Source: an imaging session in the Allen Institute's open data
# Inhibition in visual cortex while a running mouse meets new pictures

Near the surface of this mouse's primary visual cortex, about half of the inhibitory neurons grew more active whenever the pictures went away. They climbed during the pauses in a stream of images and stayed high through five minutes of blank screen. A small group of slower neurons, mostly lying beneath them, did the reverse from moment to moment. Over the first half hour with a new set of pictures, the surface cells' climb nearly doubled while the slower cells' responses shrank.

The mouse added a twist. It ran for most of the hour and reported a changed picture by braking hard, often licking too late to be rewarded. That habit makes it possible to tell apart inhibition that follows the screen from inhibition that follows the animal's action.

## The circuit and the experiment

Cortical inhibition comes from several families of interneurons. From other work, parvalbumin (PV) cells deliver fast inhibition near the cell bodies of excitatory neurons, and somatostatin (SST) cells inhibit their dendrites. Cells containing vasoactive intestinal peptide (VIP) inhibit SST cells and are inhibited by them in return. Layer 1, at the surface, has its own interneurons, mostly of the Lamp5 family. Here all families carried the same calcium indicator, jGCaMP8s. They could be watched together, but any family name given to a group below is an inference.

The recording, from the Allen Institute, covers 486 interneurons in one male mouse about five months old. They lay in eight planes, 34 to 300 µm deep, beneath a patch of cortex 400 µm wide. Each was sampled about 11 times a second. Activity is given as percentage fluorescence above baseline (ΔF/F), and differences in it as points.

For an hour, a natural image flashed for a quarter of a second every three quarters of a second. It repeated until it changed to another of eight images, and a lick 0.15 to 0.75 s after the change earned water. There were 257 changes, and 193 flashes were left out without warning. Five minutes of grey screen came before and after, and a film ended the session. The images belong to the set that this protocol introduces as novel after training, although the records do not prove that this was the mouse's first day with them. Responses began within about 50 ms of the logged flashes at every depth, so stimulus and imaging clocks agree. No pupil or eye measurements were available.

## Cells that fill the gaps gather near the surface

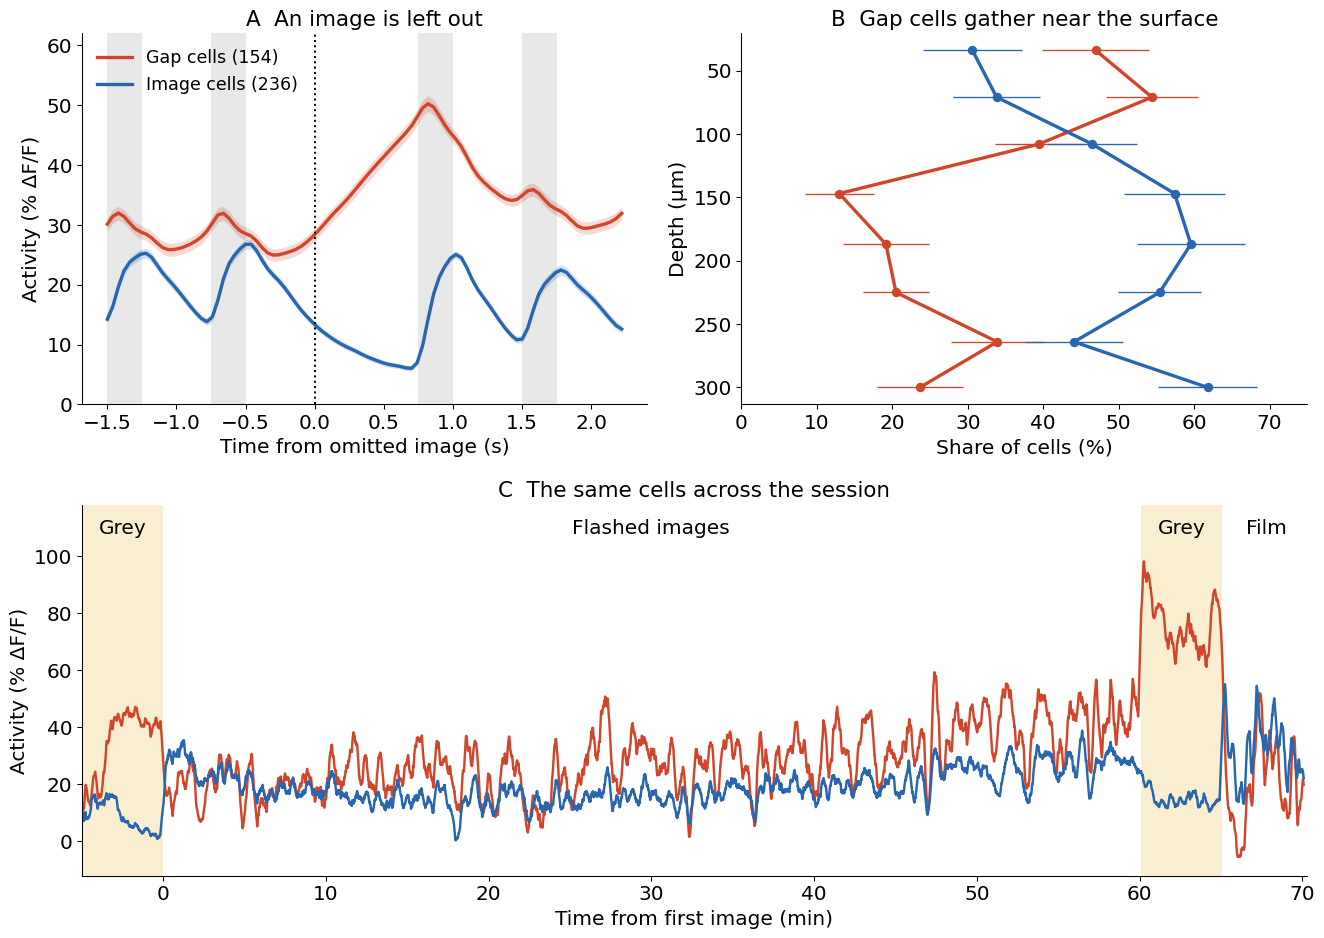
An omitted flash pulled the population in two directions (panel A; grey bars mark images). In 154 cells, 32% of the total, activity climbed through the pause, by 16 points on average. These are called gap cells here. In 236 image cells, 49%, each flash produced a rise and the pause let activity drain away. The groups are the two sides of a continuous distribution, with 96 cells unassigned. Yet a cell's place on it was very stable: preferences measured on separate halves of the omissions correlated at 0.98, and sham omissions picked out at most one cell.

Depth mattered (panel B). Gap cells made up 47% of the interneurons from 34 to 108 µm, roughly layer 1 and the top of layer 2, but only 22% of those below. Image cells went from 38% to 55%. The signal came from the cells themselves. It was present before subtracting the glow of the surrounding mesh of axons and dendrites, the neuropil, which rose less than a third as much.

Ramping during omissions is a known habit of VIP cells (Garrett et al., 2020, eLife), and many gap cells probably belong to that family. But gap cells were 47% of the population even at 34 µm, where VIP cells are usually a minority. If the nominal depths are right, other layer 1 interneurons probably ramp as well. Because those cells inhibit the tips of excitatory dendrites, a pause might increase one kind of dendritic inhibition while it removes another.

## The ramp looks more like release than surprise

A cell that responds to a missing image might be signalling a broken prediction. These gap cells suggest something simpler. Their climb began about 0.2 s after the previous image went off, which is 0.3 s before anything unexpected had happened. Once the expected moment passed, they rose at a nearly constant 25 to 27 points per second. The next image added a brief bump and then turned them down.

When the task ended, they rose for about three seconds and stayed up (panel C). Counting only times when the mouse ran, they averaged 47% in the last five minutes of the task, 79% on the grey screen, and 26% during the film. Image cells did the opposite, at 30%, 15% and 38%. Gap cells were still high in the last minute of grey, some 300 missed flashes later. They were also more active on the opening grey screen than in the first minutes of the task, 43% against 24%. Across all cells, the reaction to one omitted flash predicted the preference for minutes of grey over the film, with a correlation of 0.82.

The ramp also depended on the animal's state. It reached 20 points on the 107 omissions during steady running without licks, so changes of speed do not create it. It reached only 4 points on the 21 when the mouse stood still, although on most of those it had just braked and was licking. Running itself was not essential for high activity. Gap cells sank to 10% when the mouse rested on the opening grey screen, but held 71% during some 20 s of standing on the closing one.

The probable mechanism is a steady excitation tied to the alert state that usually accompanies running, which visual patterns hold in check through other interneurons. VIP cells are known to be excited during running and suppressed by high-contrast patterns (Millman et al., 2020, eLife). A timed expectation could still contribute, since the mouse itself kept the beat, easing its pace just before each flash was due. But none is needed to explain what these cells did on a blank screen.

## Surface surges reveal a small opposing group

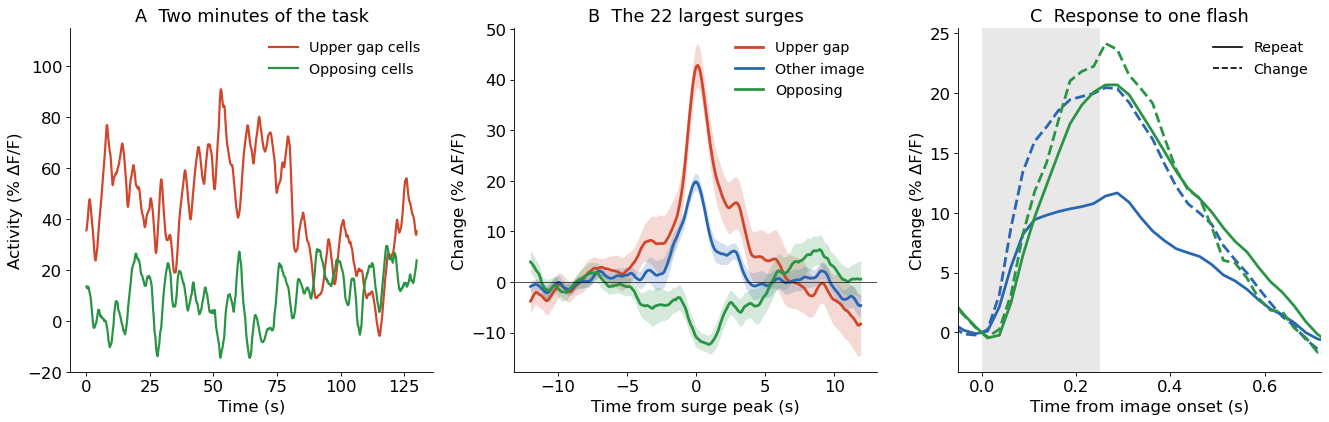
Images, running, licks and rewards together predicted a median 36% of the activity variance of deeper cells on held-out data, but only 22% in the upper three planes. Much of the remainder was shared. With those influences removed, pairs of upper gap cells still correlated at 0.33, against 0.13 for pairs of deeper image cells. The coupling spanned the field, falling only from 0.36 between near neighbours to 0.29 beyond 250 µm.

This shared activity waxed and waned over about five seconds. In its 22 largest surges, upper gap cells rose by 39 points, roughly twice their response to an omission. Running speed around the peaks was ordinary, 27 cm/s against a task average of 26, although the mouse had on average slowed about two seconds earlier. Most image cells rose too. Gap cells and image cells are thus opposed in what they do with pictures, but mostly move together in their spontaneous fluctuations.

Thirty-one image cells, 6% of the population and the far end of a continuum, were the exception. These opposing cells fell when the upper gap cells rose, with a correlation of −0.59 between the two group averages once stimuli and behaviour were accounted for. They dropped in 20 of the 22 surges (panels A and B). Cells picked this way in the first half hour all kept their negative sign in the second. The opposition also held on the final grey screen, at −0.64, where no image could impose it. Its strength is less certain than its sign, because without neuropil subtraction both correlations shrank to between −0.2 and −0.3. Still, 23 of the 31 cells were negatively correlated even in raw fluorescence, while the neuropil around them moved with the surges.

The opposing cells were chosen only for their fluctuations, yet their visual responses also stood apart (panel C, coloured as in B). They reached half of their flash response at a median 117 ms, compared with 72 ms in the other image cells. They responded strongly to repeats, and a changed image raised their response only 1.2-fold, against 2.0-fold in the others. Both differences remained, though smaller, in raw fluorescence. They were almost at baseline on the final grey screen, at 3%, and reached 56% during the film. All but two lay at 108 µm or deeper.

Late recruitment, strong drive from pictures and film, and antagonism with VIP-like cells together suggest SST cells. The faster, change-sensitive majority probably includes PV cells. The surges may be waves of arousal carried by acetylcholine, since interneuron types with more axon in layer 1 tend to be more active in aroused states, and this tracks their acetylcholine receptors (Bugeon et al., 2022, Nature). Without the pupil, that remains a guess. Nor can correlations distinguish mutual inhibition from a common input with opposite effects.

## The balance of responses shifts within half an hour

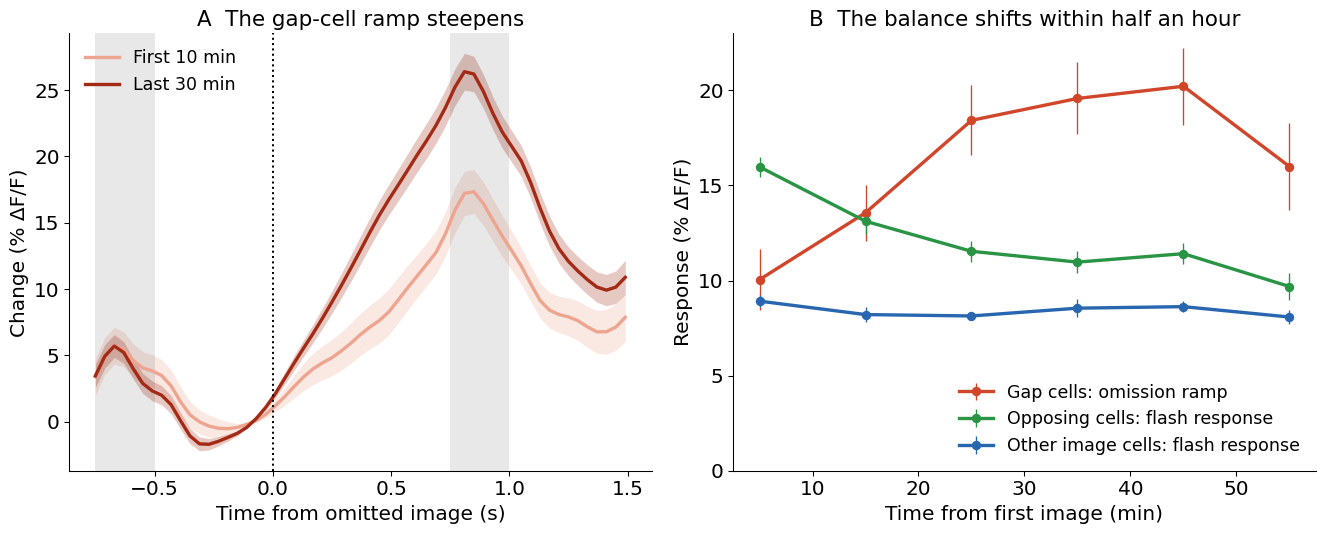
Earlier work compared whole sessions and found VIP cells driven by novel images but ramping between familiar ones (Garrett et al., 2020). Here a ramp was already present in the first five minutes with the new set, and it grew while the mouse watched. It averaged 10 points over the 31 omissions of the first ten minutes and 19 points over the 100 omissions of the last half hour. It increased in 89% of gap cells, and most of the growth was complete by 30 minutes.

The opposing cells changed in the other direction over much the same period. Their response to a repeated flash fell from 16 to 11 points, declining in 29 of the 31 cells, with image identity matched and the mouse running. In raw fluorescence the decline was about half as steep. The other image cells barely changed, going from 8.9 to 8.3 points.

Imaging drift is an unlikely cause. The planes moved less than 4 µm, and the gap cells' baseline brightness rose about 10% while their raw ramp doubled. The growth also held when only steady running was counted, from 12 to 23 points. The shift is clear only in these responses, however. All three groups brightened about equally over the hour, so the gap cells' slow gain on the image cells in the first figure depends on where the baseline is drawn.

One reading is that the opposing cells habituate to the new pictures and loosen their hold on the gap cells. Two observations urge caution. The opposing cells' average activity did not fall, only their rise with each flash. And the share of changes that ended in reward fell from 66% to 31% between the same periods. A single session cannot separate growing familiarity from a slow shift in thirst or arousal.

## Image cells report the change whether or not the mouse acts

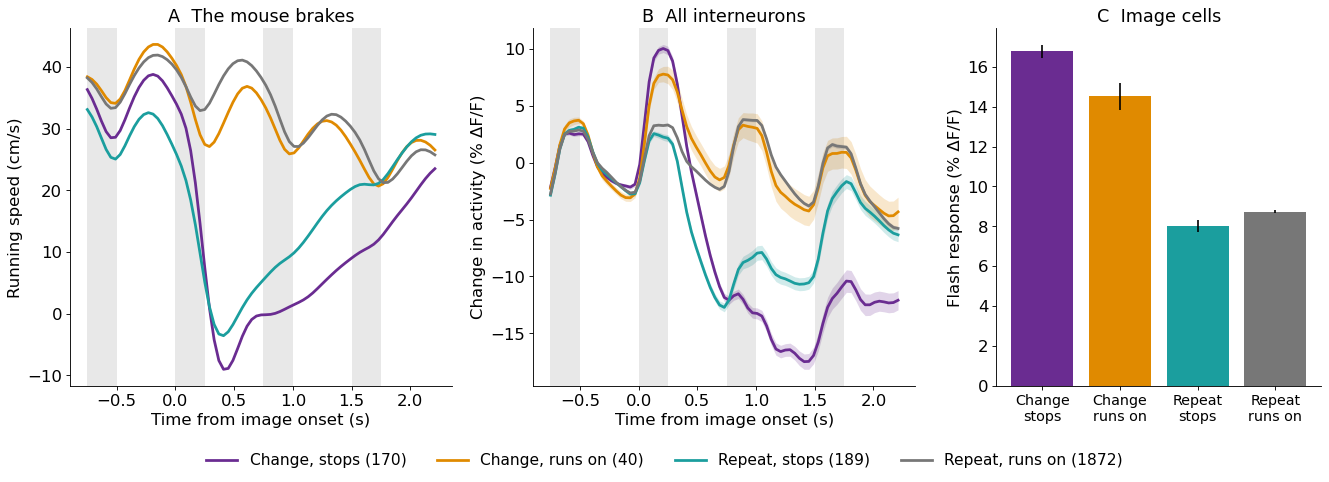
By its licks, this mouse performed poorly, earning water on 97 of 252 scored changes. Its feet tell a different story (panel A). It stopped after 78% of the 217 changes that arrived while it was running, and after only 9% of repeats. Its speed halved about 0.18 s after the change, whereas the first lick came at a median 0.69 s, close to the deadline. Of 136 changes that it missed while running, it braked for 92. Most misses were therefore not failures to see.

Taking braking as the report, the image cells sided with the screen (panel C). A change evoked 17 points when the mouse stopped and 15 when it ran on. A repeat evoked 8 points when the mouse stopped by mistake and 9 when it ran on. On held-out trials, the population pattern in the first 0.3 s ranked a change above a repeat in over 99% of pairings, even for the 40 changes that the mouse ran through. The first sample, about 30 to 120 ms after onset, already achieved 95% over all changes met while running.

There was a modest link to behaviour. The image that evoked the weakest response was also the one the mouse stopped for least, 47% of the time against 96% for the best four. Within images, however, the difference in response size between stopping and running on was about one point and not statistically reliable.

The likely source of the change signal is adaptation, in which repetition weakens the excitatory inputs carrying one picture and a new picture recruits rested ones. One missed flash restored little of the response. The same picture returning after an omission lifted the image cells from a lower starting level, but to no higher a peak than an ordinary repeat. The mouse nevertheless braked for it 46% of the time, and for the omission itself only 2% of the time. The animal reacted to a picture's return far more than to its absence.

## Broad tuning still identifies the picture

These interneurons were anything but sparse. Activity rose after a repeated flash in 419 of the 486. In about 60% of the population it rose more than when the flash was left out, whereas in gap cells the rise was largely their ramp being cut short. The typical image cell responded to six of the eight pictures with more than half its best response, and fewer than 2% responded that strongly to just one. On a sparseness scale where 0 means equal responses to all pictures and 1 means a response to only one, the median was 0.12. Their activity was a continuous swell and ebb, in which single spikes could not be resolved.

Small preferences were nevertheless dependable. The population identified the picture on 94% of single held-out flashes, where chance is 12.5%. Gap cells alone managed 60%, so they too carry some information about content. This is what one would expect if each interneuron pools many differently tuned excitatory neighbours with slightly unequal weights.

## Braking quiets interneurons at every depth

The change response was followed by a larger event of opposite sign (panel B of the last figure). About a second after a change that made the mouse stop, mean activity had fallen by 15 points from a starting level of 27%, and by 8 to 21 points in every plane. It fell reliably in 416 cells and rose in only 19. Gap cells, ordinary image cells and opposing cells all went down, so the antagonism seen during surges gave way to a common decline.

The picture alone did not cause this. When the mouse ran through a change, activity fell by less than one point, and when it stopped for a mere repeat, it fell by 10. Water was not required either. The fall was 17 points with a reward, 13 with an unrewarded lick, and 11 when the mouse stopped without licking, an order that also matches how long the stops lasted. An average over changes that ignored the running disc would have mistaken this for a long suppression by the new image.

The probable cause is loss of the excitation that accompanies locomotion, which is known to raise activity in VIP, SST and PV cells alike during visual stimulation (Pakan et al., 2016, eLife). Stopping was not the whole explanation, however. Brief stops on the grey screen lowered activity by only about 3 points, compared with 7 for lick-free stops of similar length in the task. That argues against a purely mechanical artefact of the brain shifting. The effect may depend on visual drive, without which image cells had little activity to lose, or on the stop being a decision. Excitatory cells were not recorded, so it is unknown whether they are briefly freed from inhibition or fall quiet along with it.

